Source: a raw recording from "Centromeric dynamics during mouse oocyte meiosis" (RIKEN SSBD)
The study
Confocal time-lapses of live mouse oocytes in meiosis, made to follow SUMO, PIAS ligases, Sgo2 and PP2A at centromeres, and centromeric cohesion. The collection includes SUMO2 and SUMO3 in a conjugatable form (gg), and SUMO3 in a non-conjugatable form (ga).

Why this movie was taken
It is one of these recordings, of an oocyte expressing tagged SUMO3 in the gg form, going by the folder name. Green is the tagged SUMO3; the tag is not named. Magenta is not named for this set and is probably H2B-mCherry, marking chromosomes. Places with both signals look whitish. Each frame is a maximum projection of 10 planes 2.7 µm apart, so depth is lost and objects at different heights can overlap. There are 15 frames, about 9.41 min apart, from 0 to 131.7 min; one is missing and black. The field is 30 µm (0.085 µm per pixel). The meiotic stage at time 0 is not recorded. It is one of two recordings in its session, probably consecutive parts. Whole-field jumps are probably microscope re-centring. Contrast is fixed per channel, with smoothing and gamma 0.8; bleaching is uncorrected.

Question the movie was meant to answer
Where is tagged conjugatable SUMO3 relative to the chromosomes, and does its distribution or brightness change over the recording?

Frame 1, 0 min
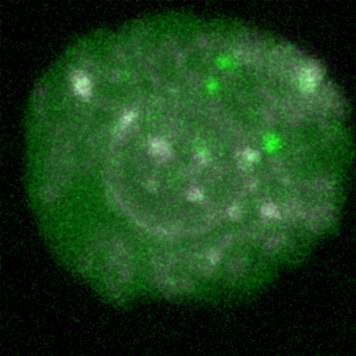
The system is a mouse oocyte, and the body nearly filling the field is probably its nucleus, the germinal vesicle. At about 27 µm across it is far too small to be the whole oocyte (roughly 75-80 µm), and it holds much more SUMO3 than the dark cytoplasm around it. SUMO3gg exposes the diglycine end that E1 and Ubc9, helped by ligases such as PIAS, attach to lysines on target proteins; SENP proteases remove it. The recording asks where this pool sits relative to chromatin and whether it changes, perhaps as meiosis resumes.

The oocyte appears to be still in prophase I, with its nuclear envelope intact: SUMO3 stops at a continuous nuclear edge and no condensed bivalents are visible. Chromatin, taking the second marker as H2B, forms a thin, nearly complete rim around a roughly 12 µm nucleolus, with diffuse patches elsewhere. SUMO3 is enriched with chromatin in compact clumps, probably chromocentres of clustered pericentromeric heterochromatin, where SUMO is also found in other mouse oocytes (PMC9194678). An oocyte with non-conjugatable SUMO3 shows nuclear filling and clumps too, so neither proves conjugation. Three SUMO3-rich foci about 1 µm wide have little chromatin signal, and a fourth, over the nucleolus, partly overlaps a chromatin patch. PML bodies are unlikely, as mouse oocytes lack them (PMC11354524); other nuclear condensates or aggregates of the tagged protein are possible. Whether this oocyte will resume meiosis is not yet known.

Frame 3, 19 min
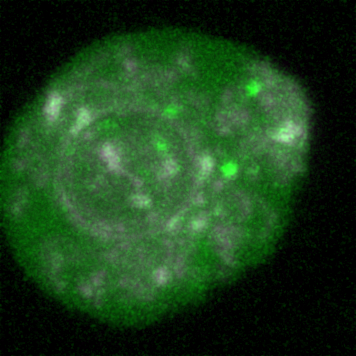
The oocyte's nucleus is shrinking and concentrating its SUMO3 while it stays in prophase I arrest or early resumption. Its projected area falls by about 8% over these 19 min and SUMO3 brightens by about as much, leaving the total nearly constant, as if the same pool were packed into less space. Other mouse oocytes reduce their germinal vesicle area by about 12% before breakdown (PMC4016838). SUMO3 is still held behind a continuous nuclear edge, the nucleolus remains, and no bivalents have condensed.

The interior is mobile. The two neighbouring chromatin-poor SUMO3 foci separate from about 2 to 5 to 7 µm in projection, while the third stays about 2 µm from its chromocentre. The fourth, over the nucleolus, becomes distinct from a chromatin patch about 2 µm away, so their earlier overlap was probably partly projection. Chromocentres also shift unequally around the nucleolus, so rigid turning in the image plane cannot explain the motion; tilting, chromatin movement or both could.

The envelope reshapes too, losing its lower indentations. In other mouse oocytes, cytoplasmic stirring driven mainly by actin shakes the nucleus and moves its condensates (PMC9424315), a probable cause here.

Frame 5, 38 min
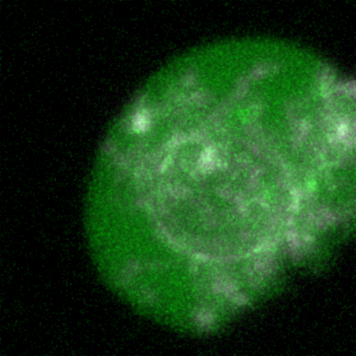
The SUMO3-rich foci appear to be coming apart while the nucleus stays sealed and goes on shrinking. All four keep their identity at 28 min, then fade within the next frame interval. At 38 min three weaker signals lie close to where foci should be once the nucleus's shift and slight turn are allowed for: two have lost more than half their contrast and spread, the third is weaker but still compact, and the fourth cannot be found. Dimming in place therefore fits better than migration. Dissolving nuclear condensates or SENP deconjugation, perhaps as kinases become active early in meiotic resumption, could release this SUMO3. A change in imaged depth could contribute, but the chromocentres keep most of their SUMO3 contrast, so it would have to be selective.

Nucleoplasmic SUMO3 meanwhile becomes more concentrated. By 28 min the nucleus has lost about 10% of its initial projected area with little change in total SUMO3, and the remaining nucleoplasm is brighter again at 38 min. SUMO3 stays with chromatin at the remaining clumps and around the nucleolus, which persists, and no bivalents have condensed. The envelope still retains SUMO3 but folds inward on one side, shallowly at 28 min and more deeply now, probably under continuing cytoskeletal force. Part of the nucleus lies outside the field at 38 min, so its total SUMO3 cannot be judged then.

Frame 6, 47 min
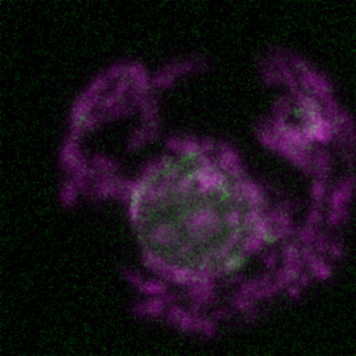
The oocyte has resumed meiosis: its nuclear envelope broke down between 38 and 47 min. The nucleoplasmic SUMO3 that stopped sharply at the nuclear edge has gone, leaving the spaces between chromatin about as dark as the cytoplasm. This pool was therefore mostly soluble and freely mobile. Mixing through an oocyte with roughly 25 times the nuclear volume would dilute it almost to background; bleaching is too gradual to explain the loss. In other oocytes, CDK1–cyclin B drives this by disassembling pores and lamina.

Chromatin (presumed H2B) still spans about the former nuclear area, now as thick, partly condensed strands, clearer partly because the SUMO3 haze has lifted; separate bivalents cannot be counted. The nucleolus persists at about 11 µm, holding weak SUMO3 within it and in small patches along its rim. A further SUMO3 patch stays with a chromatin cluster at the former nuclear periphery. An oocyte with non-conjugatable SUMO3 also keeps some in its nucleolus and chromatin patches just after breakdown, so early retention need not mean conjugation; non-covalent binding or slow escape would do. The chromatin clump over the nucleolus has lost most of its SUMO3. The earlier fading of the foci now fits early resumption better, though a depth change remains possible.

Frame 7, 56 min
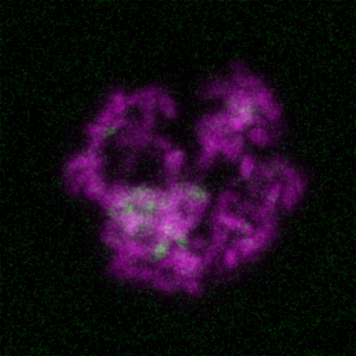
The oocyte is dismantling its nucleolus and drawing its chromatin together, soon after envelope breakdown. The round, 11 µm nucleolar body with its weak SUMO3 filling is no longer recognizable; a chromatin mass about 9 µm across lies in its place. Its rim chromatin has probably collapsed inward as the nucleolus dispersed, though tilting could hide a remnant. Some other mouse oocytes likewise condense chromatin where the nucleolus was (PMC4016838).

Chromatin now spans about 20 µm rather than 25 µm or more, and two SUMO3-bearing clumps on opposite sides, probably the same ones as before, have closed from about 19 to 12 µm. Re-centring cannot cause that. What pulls them in is not shown. In pig and human oocytes actin cables cluster the chromosomes, but mouse oocytes are reported to assemble a spindle quickly without a compact cluster (PMC10014578), so chromatin condensation, nucleolar collapse and early cytoskeletal forces are all candidates. Brighter chromatin and short rods and ovals 2–3 µm long suggest condensing bivalents, still too crowded to count.

SUMO3 remains mainly as a haze and small patches within the former perinucleolar chromatin, including one chromatin-poor focus, while most other chromatin carries little. This retained pool may be pericentromeric or nucleolar-derived; no centromere marker distinguishes them.

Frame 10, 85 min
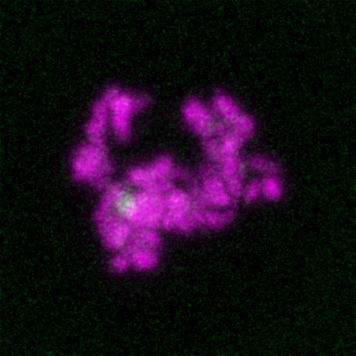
The oocyte is condensing its chromosomes into compact bivalents and drawing them closer together, as expected of early prometaphase I, about 40-45 min after envelope breakdown. Chromatin contracts from about 20 to 16-19 µm across, and loose strands become thicker, brighter rods and ovals with sharper edges. Condensin-driven compaction is a likely cause. Many bivalents still overlap too much to count, and an open gap between two chromosome arms gives no proof of a spindle, since microtubules are unlabelled.

SUMO3 redistributes over the condensing chromosomes. The haze and patches in the former perinucleolar chromatin are reduced but still present at 66 min; by 85 min one focus about 1.6 µm wide stands out at the edge of the central mass. A much fainter SUMO3 signal now follows most of the chromatin, including outer arms that were nearly bare at 66 min. It is unlikely to be leakage from the chromatin channel, because chromosomes about as bright in an oocyte with non-conjugatable SUMO3 lose this signal within about 30–40 min of breakdown. SUMO3 conjugated to chromosomal proteins is therefore plausible, from one control. The focus could be a nucleolar remnant, clustered pericentromeres or an aggregate. SUMO3 does not visibly mark every bivalent's centromeres at this sensitivity.

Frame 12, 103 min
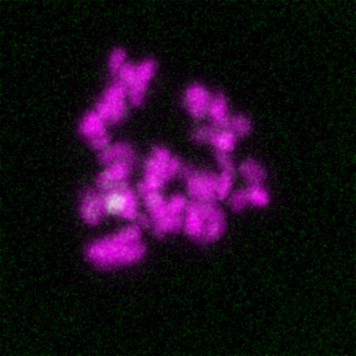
The oocyte now spaces its bivalents out rather than gathering them, about an hour after envelope breakdown. The central mass opens between 85 and 94 min and separates further by 103 min, leaving clear gaps around several thick bodies, while chromatin lengthens from about 16 to 19 µm along one axis and narrows slightly along the other. Individualization through condensation, with early microtubules pushing chromosomes outward, is probable; in other mouse oocytes, bivalents move onto the surface of a growing microtubule ball at this stage. Tilting could expose some gaps, and nothing here shows a spindle or alignment.

SUMO3 persists in one focus, which tightens modestly from about 1.6 to 1.3 µm and now coincides with bright chromatin instead of sitting partly beside it. It stays with the same chromosome cluster as neighbours shift, favouring attachment to chromatin, although overlap in depth remains possible. It could still be pericentromeric or a nucleolar remnant. The faint SUMO3 signal along the other bivalents also persists, about as strong at 94 min as at 85 min and roughly a quarter weaker at 103 min. A brighter patch in the opposite group at 94 min blends into this general signal by 103 min.

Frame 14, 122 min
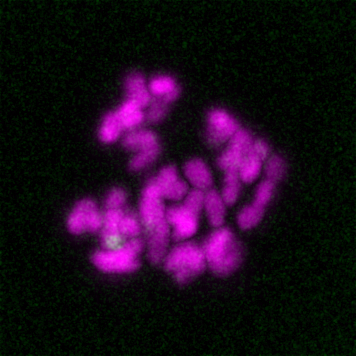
The oocyte continues to individualize its bivalents in early prometaphase I, about 75-80 min after envelope breakdown. Tangled central chromatin resolves by 122 min into discrete rods, ovals and a cross-shaped body, with dark gaps between them. The chromatin broadens from about 17 to 19 µm along one axis and shortens slightly along the other, so the group is rearranging more than expanding. Condensation with microtubule-driven sorting is a probable cause, though turning of bivalents in depth may reveal some shapes. No metaphase plate has formed.

SUMO3 is being lost from the chromosomes. The faint signal along most bivalents falls by more than half between 103 and 122 min although chromatin stays bright, so deconjugation, release or bleaching must be removing it. The single strong focus narrows from about 1.3 to 1.1 µm and loses nearly half its total signal. At 113 min it still overlaps bright chromatin at the edge of its cluster; by 122 min it lies between that cluster and a neighbouring chromatin bar, where chromatin is weaker, and its distance to the bar has closed from nearly 4 to 1.5 µm. Its earlier coincidence with bright chromatin was therefore probably partly overlap, weakening my case for attachment. A nucleolar remnant or a bivalent's pericentromeric end remains possible.

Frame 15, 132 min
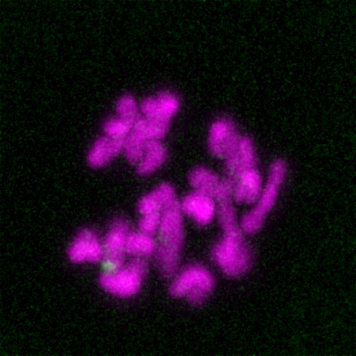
The oocyte is still in prometaphase I about 85–95 min after envelope breakdown, reorienting its bivalents without expanding the group, which stays about 19 µm across. Bivalents on the focus-bearing side move about 2 µm while those opposite move about 0.7 µm, a pattern close to a 5° turn of the group plus drift. Rotation is not the whole story, because a bright central body moves against its neighbours and the clusters resolve into more distinct rods and ovals. Microtubule-driven sorting remains probable; no metaphase plate has formed.

The last strong SUMO3 focus travels with its adjacent bivalents, slipping less than about 1 µm toward the cluster's outer edge, and becomes slightly smaller. This favours a tether or shared transport, but a pericentromeric end and a nucleolar remnant remain possible. The faint signal along the other bivalents has now almost gone, leaving only traces. Over the recording, then, SUMO3gg goes from filling the nucleus to a fading signal on most chromosomes plus one stronger focus, and finally to that focus nearly alone, with no visible centromere-wide pattern by 132 min.

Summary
The system is a mouse oocyte resuming meiosis. From 0 to 38 min its germinal vesicle stays sealed: SUMO3gg fills the nucleoplasm, with extra signal in chromatin clumps, probably chromocentres, and in several chromatin-poor foci. The nucleus shrinks by about 10% in projected area by 28 min and concentrates its SUMO3. The foci weaken by 38 min, while the envelope folds inward.

Between 38 and 47 min the envelope breaks down. The nucleoplasmic SUMO3 escapes and is diluted in the far larger cytoplasm, so most of it was probably soluble. The nucleolus outlasts the envelope but is unrecognizable by 56 min, when chromatin has drawn inward and SUMO3 remains mainly in former perinucleolar chromatin. By 85 min SUMO3 is one strong focus plus a faint signal along most bivalents; the faint signal fades almost completely by 132 min.

The chromosomes meanwhile condense into thick bivalents and, from 94 min, space out into distinct rods, ovals and crosses, probably through condensin activity and microtubule-driven sorting, though neither is labelled. At 132 min the oocyte is still in prometaphase I, with no metaphase plate.

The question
The movie answers partly. Distribution and brightness clearly change: SUMO3 fills the nucleus and overlaps chromatin clumps (0–38 min), falls near background between chromosomes after envelope breakdown (47 min), persists in former perinucleolar chromatin (56–66 min), then remains as one focus beside or over one bivalent cluster, with a weak, declining signal on most other chromosomes (85–132 min). Bleaching may contribute to slow dimming but not to the abrupt loss at 47 min.

The movie shows no SUMO3 at every centromere, but weak pools could lie below detection. An oocyte with non-conjugatable SUMO3 also fills its nucleus and chromocentres and briefly keeps some signal after breakdown, but loses it from chromosomes within about 30–40 min. The longer retention here therefore suggests conjugation, although neither movie separates conjugated from free SUMO3. Centromeres are unmarked, and projection leaves the last focus's attachment uncertain. One oocyte of each kind cannot establish a rule.

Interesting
1. The chromatin-poor SUMO3 foci fade before the envelope breaks down (28–38 min), while chromocentres keep most of their SUMO3 contrast. Early kinase activity or SENPs may dissolve nuclear condensates; PML bodies are unlikely, being absent from mouse oocytes (PMC11354524). The non-conjugatable oocyte shows no such foci. Confidence is moderate in the fading, since depth could change, and low in the cause. Thinner optical sections, nuclear speckle markers, more SUMO3ga oocytes, and CDK1 or SENP inhibition would test it.

2. One SUMO3 focus persists for at least 47 min among moving bivalents, slipping relative to them. It could be a nucleolar remnant, clustered pericentromeres or an aggregate of the tagged protein. The single non-conjugatable oocyte keeps no such focus. Confidence is high that it persists, low in its identity. Centromere and nucleolar markers, endogenous SUMO2/3 staining and more oocytes of both forms would distinguish these.

3. The nucleus shrinks and its envelope folds inward just before breakdown. Other mouse oocytes also lose about 12% of germinal vesicle area then (PMC4016838). Cytoskeletal force, loss of nuclear volume or a lamina already weakening could cause the folding, which the non-conjugatable oocyte shows too. Confidence is good in the shape change, low in any causal link to breakdown. Labelled lamin and microtubules, with actin or microtubule inhibitors and more oocytes, would test it.

